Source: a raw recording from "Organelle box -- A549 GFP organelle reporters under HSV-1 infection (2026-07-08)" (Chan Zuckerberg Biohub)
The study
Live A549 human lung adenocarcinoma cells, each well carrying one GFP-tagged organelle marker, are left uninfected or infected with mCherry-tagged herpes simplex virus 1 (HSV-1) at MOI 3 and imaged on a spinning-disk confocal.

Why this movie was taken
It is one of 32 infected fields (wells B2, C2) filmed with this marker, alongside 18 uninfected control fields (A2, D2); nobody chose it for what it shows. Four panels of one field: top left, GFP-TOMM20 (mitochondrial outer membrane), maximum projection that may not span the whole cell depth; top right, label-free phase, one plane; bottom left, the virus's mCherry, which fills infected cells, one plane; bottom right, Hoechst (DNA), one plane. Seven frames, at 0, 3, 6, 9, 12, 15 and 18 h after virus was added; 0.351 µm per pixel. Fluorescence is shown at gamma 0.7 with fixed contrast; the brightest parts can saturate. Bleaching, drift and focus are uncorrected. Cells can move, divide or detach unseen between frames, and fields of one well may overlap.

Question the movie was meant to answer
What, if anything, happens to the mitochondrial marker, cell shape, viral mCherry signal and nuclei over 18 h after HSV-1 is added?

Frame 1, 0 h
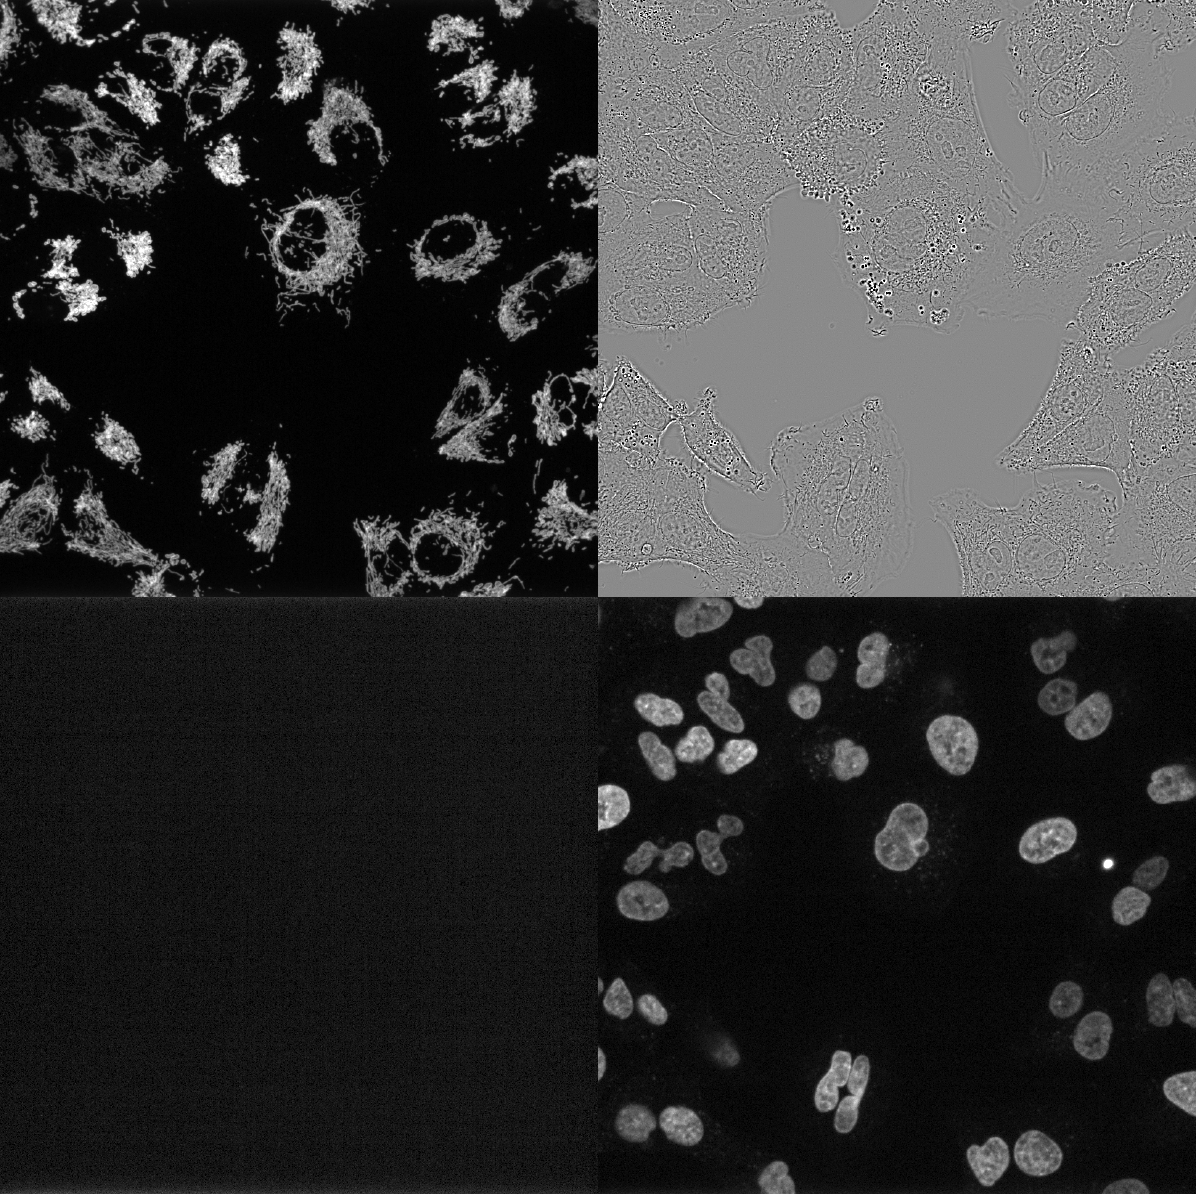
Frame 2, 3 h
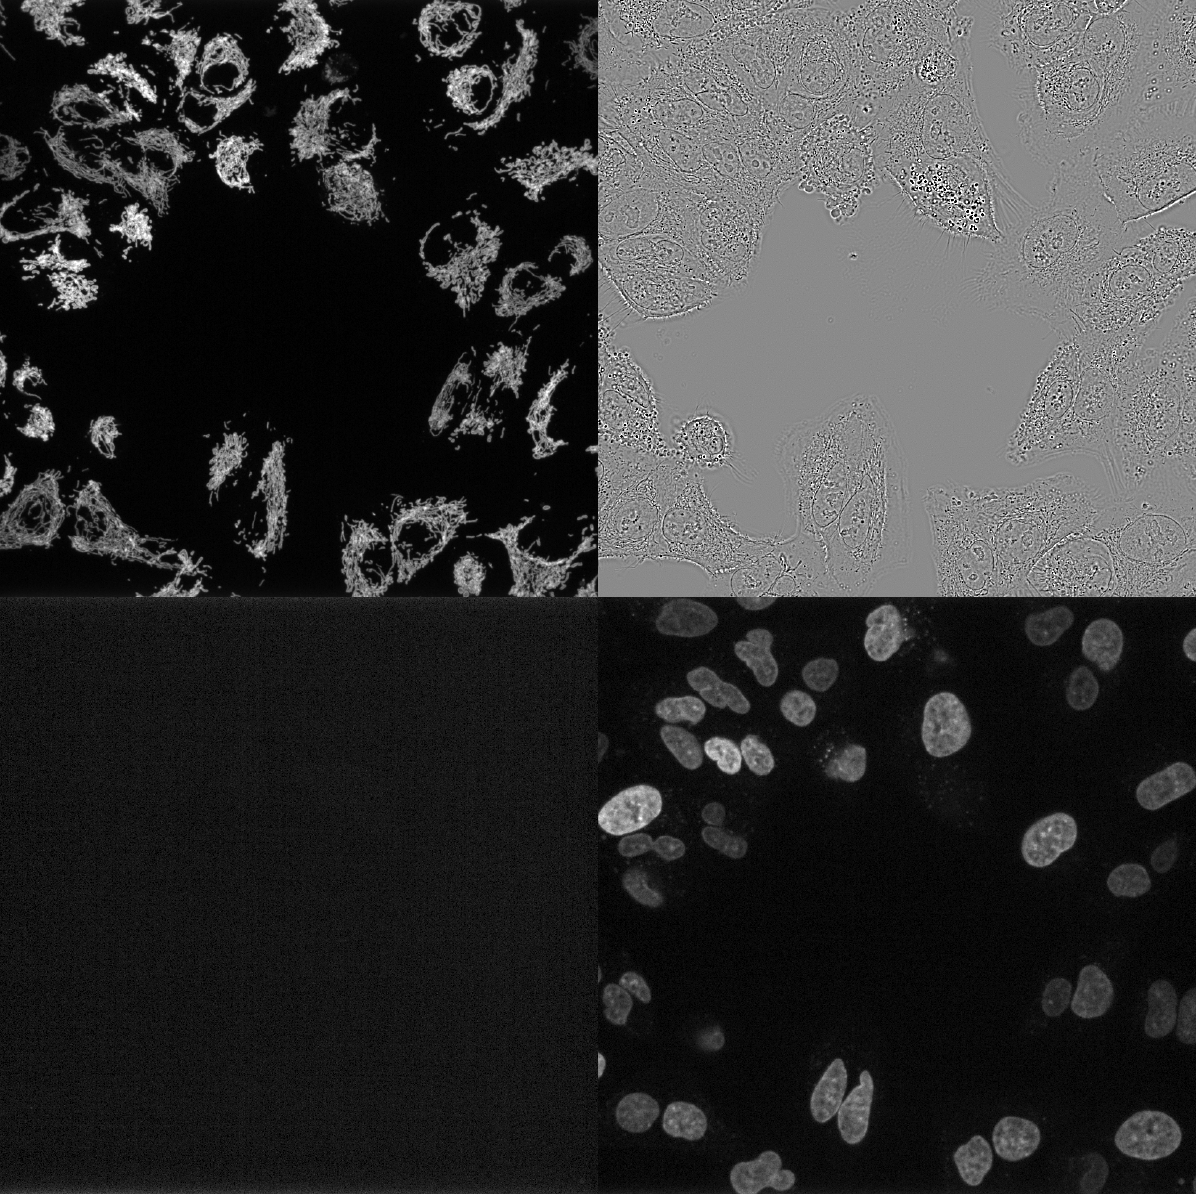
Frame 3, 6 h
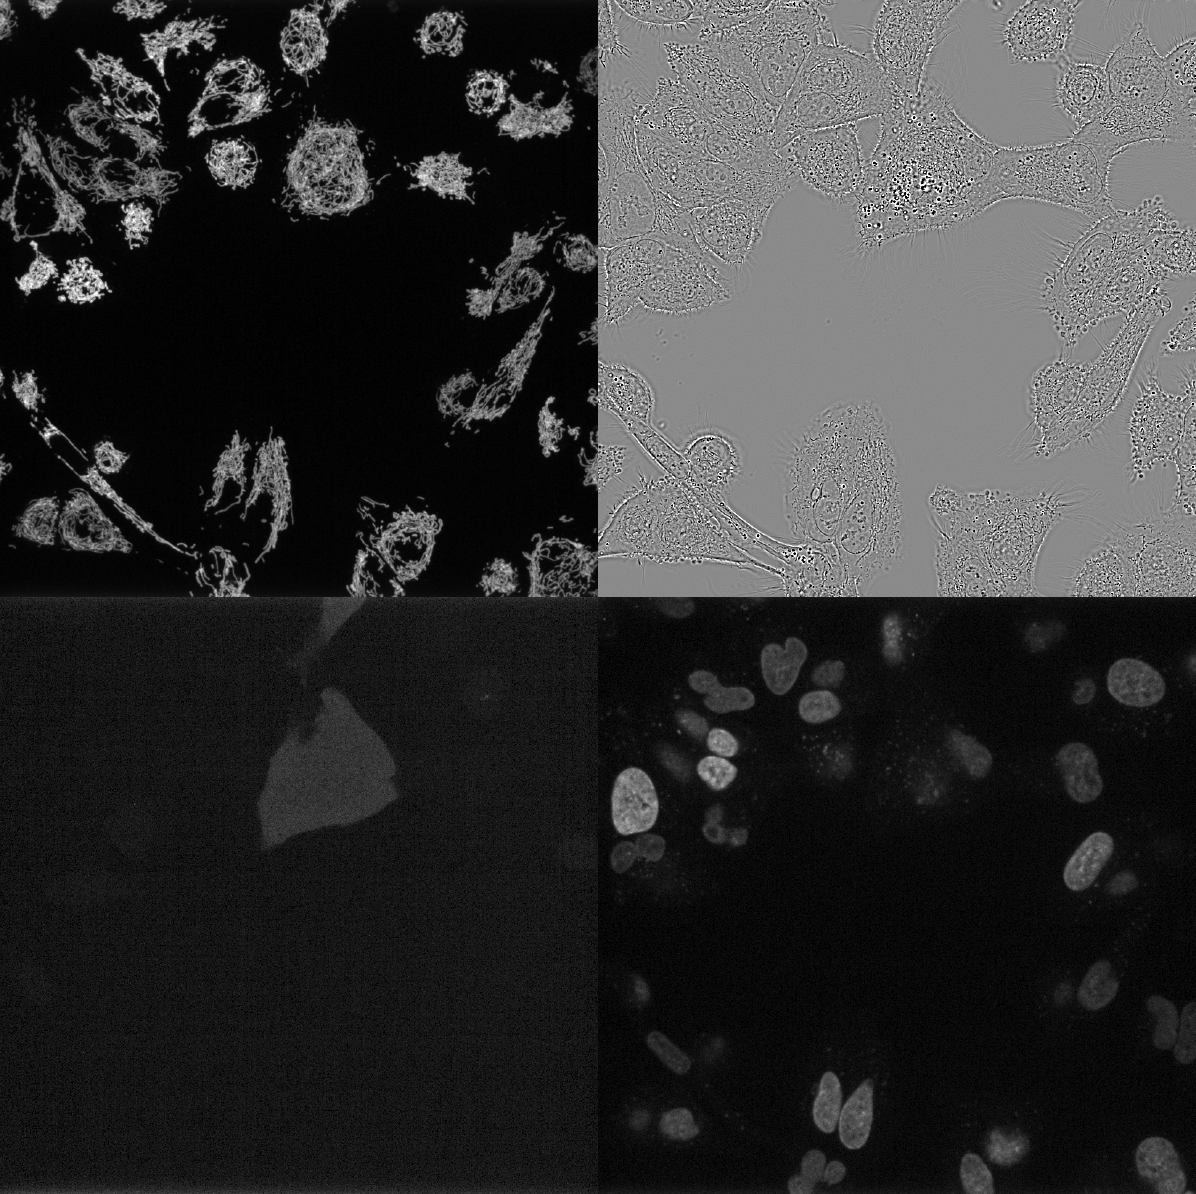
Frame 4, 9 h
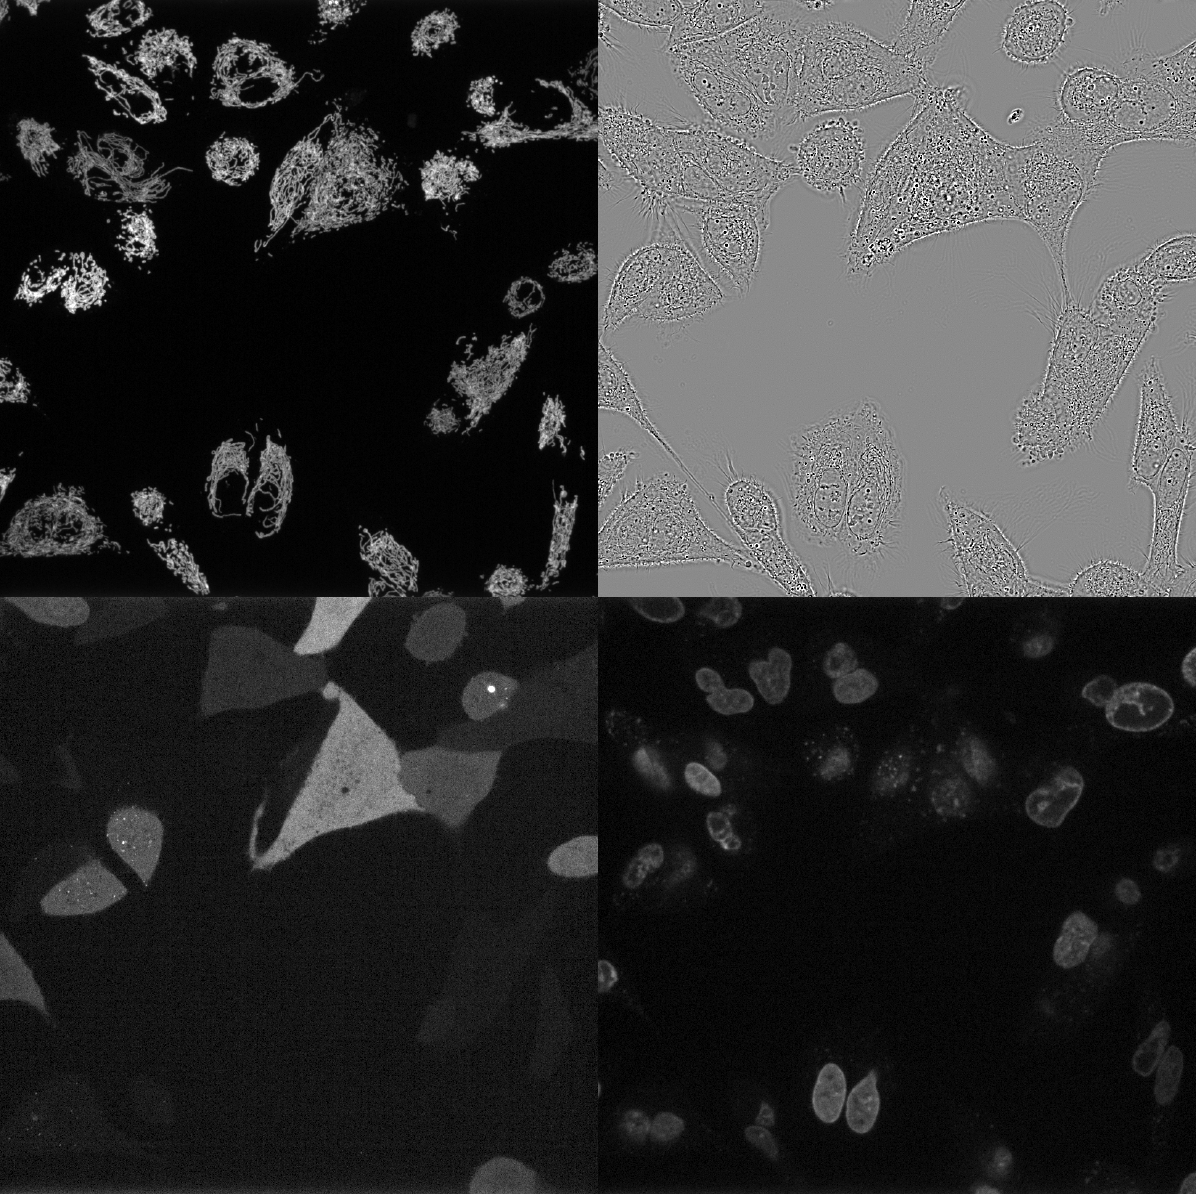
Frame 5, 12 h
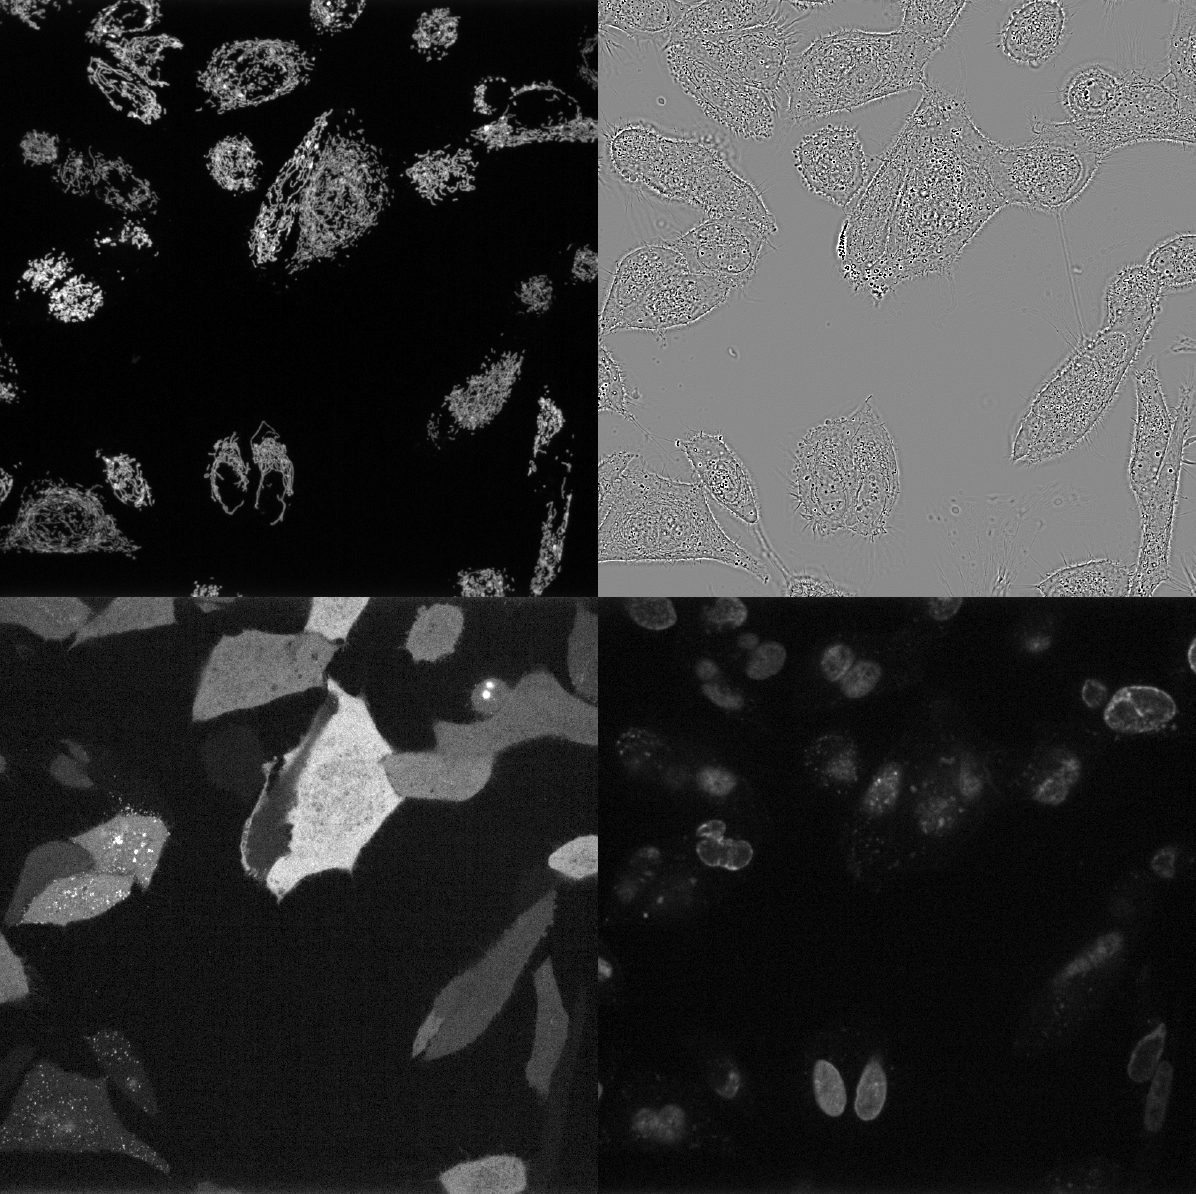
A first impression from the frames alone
Mitochondria lengthen before most cells show mCherry, then shorten as mCherry appears. Seen: short rods at 0 h become long tubules by 6-9 h, including in mCherry-negative cells, then short pieces in many positive cells at 12-15 h. The notes measured fewer tubule ends at 6 h and more by 18 h, with no dip in controls and the same order in three infected fields. Known: other HSV-1 infections elongate mitochondria early and fragment them later. Inference: an early stress or innate response that favours fusion is later overridden by viral expression. By 18 h end density only returns to about control level, so the late phase may be loss of the lengthening rather than true fragmentation.

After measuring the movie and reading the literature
Mitochondria lengthen, then shorten, during herpes infection
In all three infected fields examined, but none of three uninfected ones, mitochondria in lung cells formed longer threads within 3 to 6 hours of adding herpes virus, before most cells showed the virus's red signal, and then returned to shorter pieces by 15 to 18 hours.

Not testable here: whether virus-free inoculum does the same, whether each cell switches at its own mCherry onset, and whether cell thickness contributes.

HSV-1 papers disagree about mitochondria: some report elongation, others fragmentation. This movie shows lengthening followed by shortening, in 3 of 3 infected fields from two wells and 0 of 3 controls from two wells. At 0 h, A549 mitochondria are short rods and tubules everywhere. By 3 h ends per skeleton length have fallen, and by 6-9 h they are lowest (main 18.6 to 15.7; B2 fields 18.2 to 15.7 and 19.8 to 15.1), while controls stay at 18.5-20.9. Network pieces in sparse regions grow from 9-10 to 13-15 µm. Long loops and strands are plain by eye in the lower pair, the left group and the second well, against persistent short fragments in a control.

At 6 h only 4-12% of GFP area is mCherry-positive, and dark tiles lengthen on their own in 3 of 3 fields. Lengthening therefore precedes visible expression. These cells were probably already infected, but that is inferred; one pair lengthens strongly and never becomes clearly positive.

The second half of the claim, shortening as mCherry appears, is weaker. Ends rise with local mCherry in 6 of 6 field-frames at 12-15 h, significantly in 2; by 18 h the link is gone in two fields. Only 1 of 4 outlined units, the left group, shows the whole order. The slender cell is measurably shorter only at 18 h, long after its mCherry rose, and the dark pair also shortens. Dark tiles shorten by 15 h too. Expression may hasten the reversal, but time and general stress are not separated from it.

Raw end density only returns to control level. Matched control tiles have 2.0-3.4 fewer ends at 15-18 h, which suggests true fragmentation but rests on the matching.

Could the display make this? Dimming and noise do not, and blur acts oppositely to the early dip. The 2D maximum projection could: cells retract, and matching on density removes most of the 6 h dip in one field, though the 3 h dip survives in all three. Averaging over tiles hides single cells, and 3 h gaps and six opened fields of 50 limit the claim.

The innate-response mechanism is untested; loss of host protein synthesis fits as well. The nearest opened paper, PMC11045090, reports elongation at 4-12 h and cites fragmentation after 18 h. What remains new is seeing both in one live series against a viral reporter, with lengthening by 3 h.

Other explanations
1. Inoculum or medium change alone drives the early phase, about 20%. For: field-wide, by 3 h, and in the pair that stays dark. Against: would need a later, separate cause for reversal and its mCherry association. No virus-free inoculum is described.
2. Cell rounding, thickening or lower crowding alters apparent length in projection, about 10-15% as sole cause. For: GFP-covered area falls 0.40 to 0.28 in main while controls grow; matching shrinks the 6 h dip, to near control in B2_7; adding skeleton density as covariate takes it to 0.03 there and -0.8 in main. Against: long tubules are plain in sparse parts; 3 h dip survives matching in 3 of 3.
3. Dimming, noise or focus, under 5% for the early phase. 0.8x scaling and noise move ends by 0.4 or less; controls dim alike; blur raises ends (15.7 to 20.0), so it cannot make the dip but could add to the late rise.
4. Retraction, death or time-dependent stress as main cause of late shortening, about 25%. For: dark pair and dark tiles shorten by 15 h. Against: positive tiles exceed dark tiles at 12 and 15 h.
5. Well-position effect: two wells per condition, cannot be excluded.

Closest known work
Nearest: PMC11045090 (opened, passages): HSV-1 elongates mitochondria at 4-12 hpi (2.0 to 2.8-2.9 µm at 8-12 hpi), and its discussion, citing others, says they are fragmented after 18 hpi. Same order. Differs: separate fixed/cryo samples; late fragmentation cited, not followed; elongation assigned to advancing infection.
PMC9262197 (opened, passages): U2OS/HFF, elongated, branched mitochondria, progressive, no reversal.
PMC7948757 (opened, passages): HFF, TOM20, late elongated networks; suggests RIG-I/MAVS.
PMC8609356 (opened, passages): THP-1 fragmentation; cites UL12.5 hyperfusion in mouse cells and DRP1-linked fragmentation in HaCaT.
PMC13585023 (preprint, opened, passages): L-OPA1 loss, smaller mitochondria; no early lengthening in passages read.
PMC13336329 (review, opened, passages): stress-induced hyperfusion. PMC12716837 (opened, passages): nothing relevant in passages read. PMC11083458: abstract only.
Left as new: both phases followed in one live time-lapse against a viral reporter, in A549, with lengthening by 3 h and before visible mCherry. Not found in my searches.

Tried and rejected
Not run: full per-cell tracking, z-stack thickness test, the other 44 fields, mock inoculum.
Against or null: mCherry correlation significant in 2 of 6 field-frames at 12-15 h and absent at 18 h in two of three fields. Dark tiles also shorten by 15 h (B2_7 18.4, n=3; B2_2 17.7, n=5); the few dark tiles at 18 h are low (n=3 pooled, 14.4). Raw tile change 0 to 18 h is +1.3, +1.5, -0.9 infected and +0.6, -0.1, +2.6 controls: no late excess. Regression including skeleton density removes most of the 6 h dip in two fields (main -0.8, B2_7 0.0); possible over-adjustment, since longer, thinner tubules raise that covariate. Matched main field is at control level by 9 h (+0.2). Tiles with skeleton over 200 px: too few, erratic. Median fragment length is pixel-quantised and barely moves. Left group's branch-free segment length is erratic (11.0, 8.1, 9.9, 12.6, 6.7, 9.9, 6.0).
Dimming and noise rejected as cause of early dip. Two scripts stopped on errors; the 12-15 h split, mCherry area and isolated-object parts were rerun in a check, but the tile L>300 and matched-value robustness loop was not.

